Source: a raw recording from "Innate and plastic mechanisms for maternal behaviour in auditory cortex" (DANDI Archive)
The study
The authors image calcium in excitatory or inhibitory neurons of the auditory cortex of female mice while playing pure tones, pup distress calls or calls changed in tempo. They ask how much of the cortex's sensitivity to pup calls is innate, and how experience with pups and oxytocin shape it.

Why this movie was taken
Virgin females co-housed with a mother and litter were tested for pup retrieval every 12 h and imaged at baseline, at first retrieval and 24 h later. This is the first-retrieval stage (C57BL/6), in vivo, with pure tones in half-octave steps; sound times are not stored. Two-photon imaging of a calcium indicator (name not recorded) in inhibitory neurons; brighter means calcium rising with firing. One grey panel, 228 frames, about 0.26 s apart, 0 to 58.11 s, an excerpt (raw frames 765-998 of 1450). A running mean of 7 frames (1.8 s) and spatial smoothing blur fast events; fine flickering grain is photon noise. Motion and bleaching are not corrected; contrast is fixed within the movie. Scale not recorded; the picture may be rotated or mirrored.

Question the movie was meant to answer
Do the labelled inhibitory neurons change in brightness while tones are played, and if so which ones, when and by how much?

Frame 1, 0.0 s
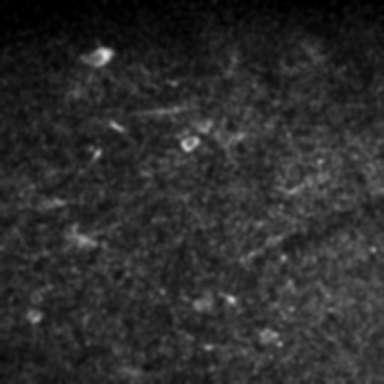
The labelled cells are inhibitory interneurons of the auditory cortex, scattered among unlabelled excitatory neurons whose firing they restrain by releasing GABA. When a tone arrives, thalamic and local excitatory inputs depolarise those interneurons tuned to its frequency. Their spikes open voltage-gated calcium channels, and the indicator brightens within a fraction of a second, then fades more slowly as calcium is pumped out. Half-octave tone steps should therefore recruit different cells at different moments. The study asks whether such inhibition shifts as a virgin female begins retrieving pups, a change in which oxytocin may take part.

At this moment only a few cell bodies stand out. One soma near the middle of the upper half forms a ring, because its nucleus contains little indicator, a pattern usual in healthy cells. The brightest soma, far to one side of it, tapers into a process, and several dimmer somata lie in the opposite half of the field. Short streaks are probably dendrites crossing the imaging plane, and the mottled haze is fine neurites (neuropil). Dark bands are probably blood vessels.

A single frame cannot separate firing from strong indicator expression, so the brightest soma may be active or simply well labelled. This frame serves as the reference for later changes.

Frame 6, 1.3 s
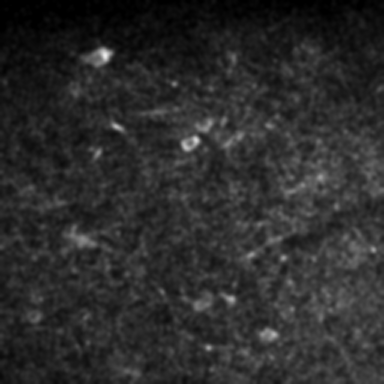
The interneurons show no clear, shared calcium response over this 1.3 s. The ring-shaped soma holds steady, so its firing has probably not changed much, and the brightest soma keeps its glow with at most a slight loss.

Two somata in the opposite half drift in opposite directions: the small round one near the side edge dims by about a quarter, while the one farthest from it brightens a little and becomes more compact. Calcium being cleared from the first cell as the second begins to fire would produce this. Fine processes change as well: a few dendrite-like streaks on the side of the dimming cell fade, another beside the ring-shaped cell sharpens, and a bright spot touching the brightening soma disappears. A slight local movement could add to this, but the wider pattern of cells and processes stays in place, so no general shift of the tissue is evident. A later rise and decay in the brightening soma, with its outline unchanged, would favour firing.

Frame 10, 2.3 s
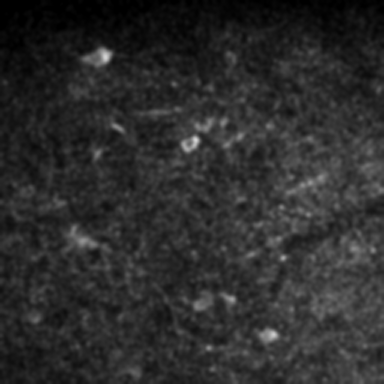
The interneurons still show no convincing tone response, and the cortex stays close to its starting plane. Overall brightness is unchanged, the main cells and the probable blood vessel keep their places, and the pattern of fine processes is about as stable as photon noise allows. Small local changes remain. The dendrite beside the vessel fades and breaks into fragments, while a parallel one across the vessel becomes a more continuous beaded line. Local dendritic calcium, slight movement or noise in such thin processes could each explain this.

The ring-shaped soma holds steady and the brightest soma loses a little more. The soma that brightened earlier keeps rising and is by now roughly half again as bright above its surroundings as at the start, without a decay. Firing there remains possible, although nothing yet links it to a sound.

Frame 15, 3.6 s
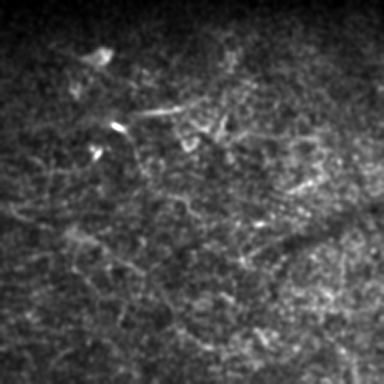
The labelled neurites now take up calcium together, which is what a tone driving many interneurons and their inputs at once would produce. With the averaging allowed for, the neuropil signal starts to climb near 3.1 s and roughly doubles within half a second. Nearly all of the imaged tissue gains and almost nothing dims. A short stub and a forked process near the ring-shaped soma become the brightest structures, long branching neurites light up on several sides, and the dendrite beside the vessel returns.

A depth shift alone would brighten some structures and dim others, and would change thin processes more than somata about 10 µm across [PMC7318612]. Here the vessel keeps its place and the somata do not dim. The paired somata only lose contrast against the brighter haze, and a calcium-filled neurite crosses the soma that brightened earlier, so its outline looks redrawn. The ring opens along one edge, so a small movement may accompany the event.

The ring-shaped and tapered somata gain about a fifth, partly from surrounding haze, so the response lies mainly in fine processes. Without sound times, a tone is the likely cause but not a demonstrated one.

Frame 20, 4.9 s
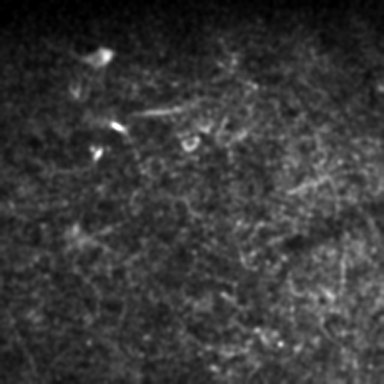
The neurites are clearing the calcium they took up. Dendrites and neuropil hold until about 4.1 s and then dim, most clearly after 4.4 s. The running mean stretches this: the underlying signal peaked near 3.7 s and was almost back down about a second later. A rise of half a second followed by a slower fall is the shape expected when calcium enters during a short burst and is then pumped out.

Structures dim at different rates. The long neurite running from near the ring-shaped soma and the dendrite beside the vessel fade, while the stub, the forked process and some processes beyond the vessel stay bright. Those branches probably keep receiving input, or clear calcium more slowly. The ring regains contrast as the haze around it falls. Slight movement may change the look of the thinnest processes, but cells and vessel remain in place.

No cell body shows a transient of its own, so the probable tone response is still carried by neurites.

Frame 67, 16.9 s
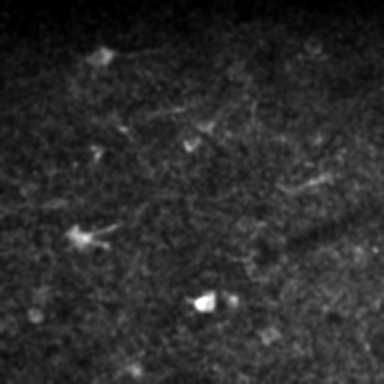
The neurites respond a second time, and the cortex then really does shift. A brief neuropil rise starts near 8.2 s, about 5.1 s after the first, and lights up many of the same processes, as a regularly repeated tone would do. As it fades, the soma with thick processes and a soma that had been only a faint patch brighten near 9.7 s.

From about 10 s the tissue leaves its plane. Neurites near the vessel are exchanged for others, and near 13.1 s the ring-shaped and tapered somata lose roughly a third to a half of their signal within about half a second. The former faint patch becomes the very bright soma at the same time, reaching about three times its starting level, and another soma flares near the edge of the field. This exchange shows that displacement contributes. It also falls about 5.1 s after the second neuropil rise, so a tone may have driven these cells to fire, or startled the animal into moving.

The very bright soma dims modestly from about 14.3 s with its outline kept, as calcium clearance would produce. The ring-shaped and tapered somata stay dim to 16.9 s, so the tissue has not fully returned.

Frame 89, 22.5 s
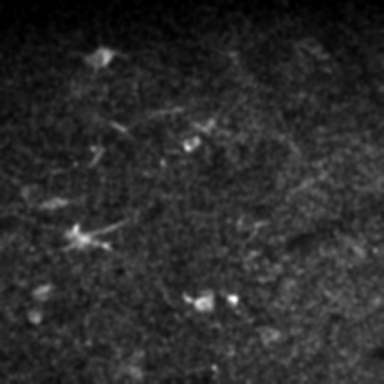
The neurites probably respond again while the cortex moves back towards its earlier plane. Neuropil brightens from about 18 s, close to the 5.1 s spacing of the earlier rises, most strongly on both sides of the vessel. It peaks near 19.6 s and is gone by 22.5 s. This rise is slower and longer than the first two, lasting some seconds, so it may combine a tone response with the tissue's return or with arousal.

The ring-shaped and tapered somata, dim since about 13 s, regain about a fifth of their signal, which marks the return. The cell with thick processes fades while a long neurite appears beside it, then sharpens again as that neurite disappears. The very bright soma falls by about a third. Calcium clearance after its earlier activity would do this, and so would leaving focus, and the movement prevents a choice.

The small neighbour of the very bright soma changes from elongated to compact and ends about a quarter brighter, while two somata on the opposite side become clearer. Neither change is a convincing tone response.

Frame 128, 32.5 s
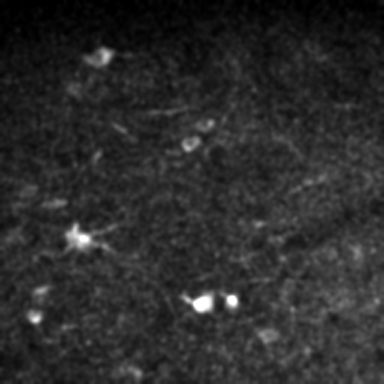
Interneuron cell bodies now join the probable tone responses. Neuropil calcium rises abruptly near 23.6 and again near 28.7 s, keeping the 5.1 s spacing, and in both cases nearly all the tissue gains and the rise outpaces the fall. With the first rise the small soma near the side edge brightens strongly, to nearly three times its earlier level above surroundings, and stays raised for several seconds before declining. The small neighbour of the very bright soma and the thick-process cell also brighten. The ring-shaped soma hardly changes against its surroundings, so spikes followed by calcium clearance fit better than a focus shift. With the second rise the long neurite beside the thick-process cell lights up again, but the side-edge soma shows no new rise.

The thick-process cell and the very bright soma both fade by about 28 s and then climb together through 32.0 s. Over the last two seconds the ring-shaped soma dims by about a quarter, as it did when the tissue shifted near 13 s, so displacement probably adds to the very bright soma's final peak.

A spot on a thin process near the vessel brightens briefly near 31.3 s, with a faint rise in the neuropil around it. A brief local calcium event is likely there.

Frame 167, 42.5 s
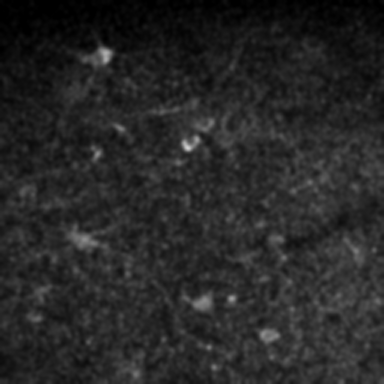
Different interneurons brighten at different moments here, and then all fall quiet. The very bright soma, its neighbour and the thick-process cell have already dimmed by about 33.3 s, as the ring-shaped and tapered somata pass through a brief dip, so a small displacement probably helped end that peak. Near 34 s the neuropil takes up calcium again, on the 5.1 s spacing but more weakly, and the long neurite beside the thick-process cell lights up with it.

The very bright soma, its neighbour and the thick-process cell then rise together, peaking near 36.8 s and fading by about 38 s. No other structures dim and the ring-shaped soma is steady, so shared firing about 3 s after the neuropil rise is a better explanation than a change of focus.

The soma beyond the pair and the neighbour brighten next, from 38.7 to 39.9 s, almost exactly when the following tone would be expected, although the neuropil barely responds. Their rise over about half a second and slower fall suit a calcium transient, perhaps to a tone that few other processes prefer. From about 41 s all these cells decline with their places kept, and at 42.5 s the soma beyond is back to its level of 32.5 s.

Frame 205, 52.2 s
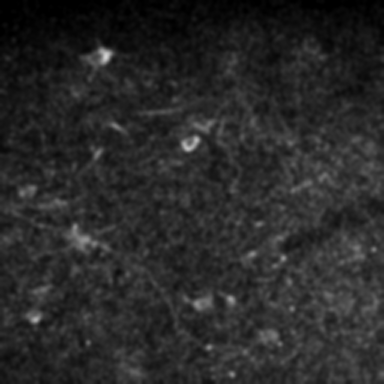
Neurites respond twice more, and two interneuron somata brighten briefly between the responses. Neuropil calcium climbs abruptly near 44.0 and 49.2 s, with nearly all the tissue gaining each time. The 5.1 s spacing therefore continues through the quiet step near 39 s, where one would expect a tone that the neuropil does not prefer. Processes on both sides of the vessel brighten and fade in place, which favours a calcium response.

The small neighbour of the very bright soma peaks near 46.3 s, about 2 s after the first rise, and the very bright soma peaks near 48.1 s. The thick-process cell gains little, the soma beyond the pair gains moderately, and the ring-shaped and tapered somata do not dim. Firing of the pair is therefore likely, but their sharpest peaks last well under a second, so a momentary shift of either cell into focus is still possible. The two cells peak at different times, so one shared movement would not explain both.

The very bright soma has already fallen before the second neuropil rise, and by 52.2 s it is dim again with nearly the same angular outline and side process. After that rise, a long curved neurite and the small soma near the side edge stand out.

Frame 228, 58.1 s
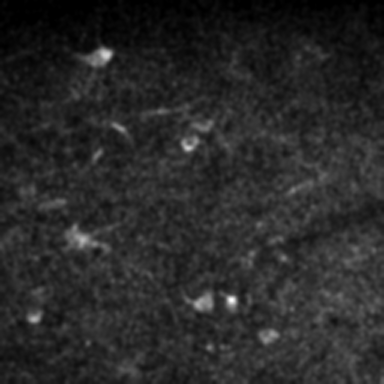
Two interneurons fire, in all likelihood, just after another probable tone response: the very bright soma's small neighbour and the small soma near the side edge. Neuropil calcium climbs near 54.3 s, again on the 5.1 s spacing, and almost all the tissue gains. Both somata lose contrast against this haze without becoming dimmer. As the neuropil fades, both flare near 56.2 s, roughly doubling above their surroundings, and are clearly dimmer by 58.1 s. The side-edge soma rises within about half a second and declines over the next one and a half, as spikes followed by calcium clearance would produce.

The thick-process cell and a nearby process brighten with them to a lesser degree. The ring-shaped and very bright somata change little and nothing bright disappears, so a focus shift is a weaker explanation. The delay of nearly 2 s after the neuropil rise is long for a direct response to a short tone. Late network activity, a response to the sound's end or movement triggered by the sound could each account for it.

The tapered soma gains about a third during the neuropil rise. The very bright soma does not repeat its earlier rise, and the tissue ends with its cells in their usual places. Without sound times, none of these changes can be assigned to a particular tone.

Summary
The labelled interneurons restrain auditory cortical circuits by releasing GABA, and their spikes admit calcium that brightens the indicator. The main event is a repeated calcium rise in their neurites and neuropil. Rises start near 3.1, 8.2, 18, 23.6, 28.7, 34, 44, 49.2 and 54.3 s, on a grid of about 5.1 s. The clear ones roughly double the signal within half a second and fade over about a second, and nearly all the tissue gains each time. That fits calcium responses to regularly spaced tones far better than repeated depth movements. One real displacement occurs between about 10 and 19 s, when the ring-shaped and tapered somata dim and other structures appear, with a smaller one near 33 s. The very bright soma is faint at 0 s, strong from about 12.5 to 18.5 s, then again near 29-33 s and 36-38 s, with a smaller rise near 47-48.5 s. Displacement contributes to its first peak and probably to that near 32.5 s, so only the later ones are likely to be mainly firing. Its small neighbour and the side-edge soma brighten together from about 23.5 s and flare again near 56.2 s. The tissue ends near its starting plane.

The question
The labelled processes very probably do respond to tones, and some cell bodies probably do, but without sound times no response can be tied to a given tone. The regular neuropil rises are the strongest evidence. A second tone recording from this mouse and one from another mouse show rises on the same 5.1 s grid. A third tone recording shows no clear 5.1 s rhythm, and neither do two pup-call recordings. Among somata, the side-edge cell nearly triples above its surroundings after the 23.6 s rise and doubles near 56.2 s. The very bright soma's neighbour brightens at both times and near 39 s. The soma beyond the pair brightens near 39 s, on the grid, when the neuropil is nearly silent. The very bright soma changes most, about threefold by 14 s, but its display saturates and the tissue was moving. The ring-shaped soma shows no clear transient, and the tapered one rises modestly with the first and last episodes. Neuropil haze can alter a cell's apparent frequency preference unless it is subtracted [PMC7269667].

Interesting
1. The neuropil responds strongly on some steps of the 5.1 s grid, weakly near 13-14 s and hardly at all near 39 s. With half-octave steps, this could be frequency tuning, the weak steps being tones this patch does not prefer. I am confident of the spacing and fairly confident that tones cause it. Sounds also evoke small body movements that drive activity elsewhere in cortex [PMC9905016], so sound times, silent trials and body tracking would be needed to separate the two.

2. Several somata peak late: the neighbour and side-edge cell about 2 s after the 54.3 s rise, the very bright and thick-process cells about 3 s after the 34 s rise. This could be late network activity, a response to the sound's end, or arousal after the tone. My confidence in real firing is moderate. Faster imaging with a second, calcium-insensitive fluorophore would test it.

3. The ring-shaped soma keeps a dark nucleus in many views, while the very bright soma looks filled. This could reflect different interneuron types, indicator entering the nucleus, or optical sections missing the nucleus. My confidence is low. Depth stacks and subtype staining afterwards would tell.

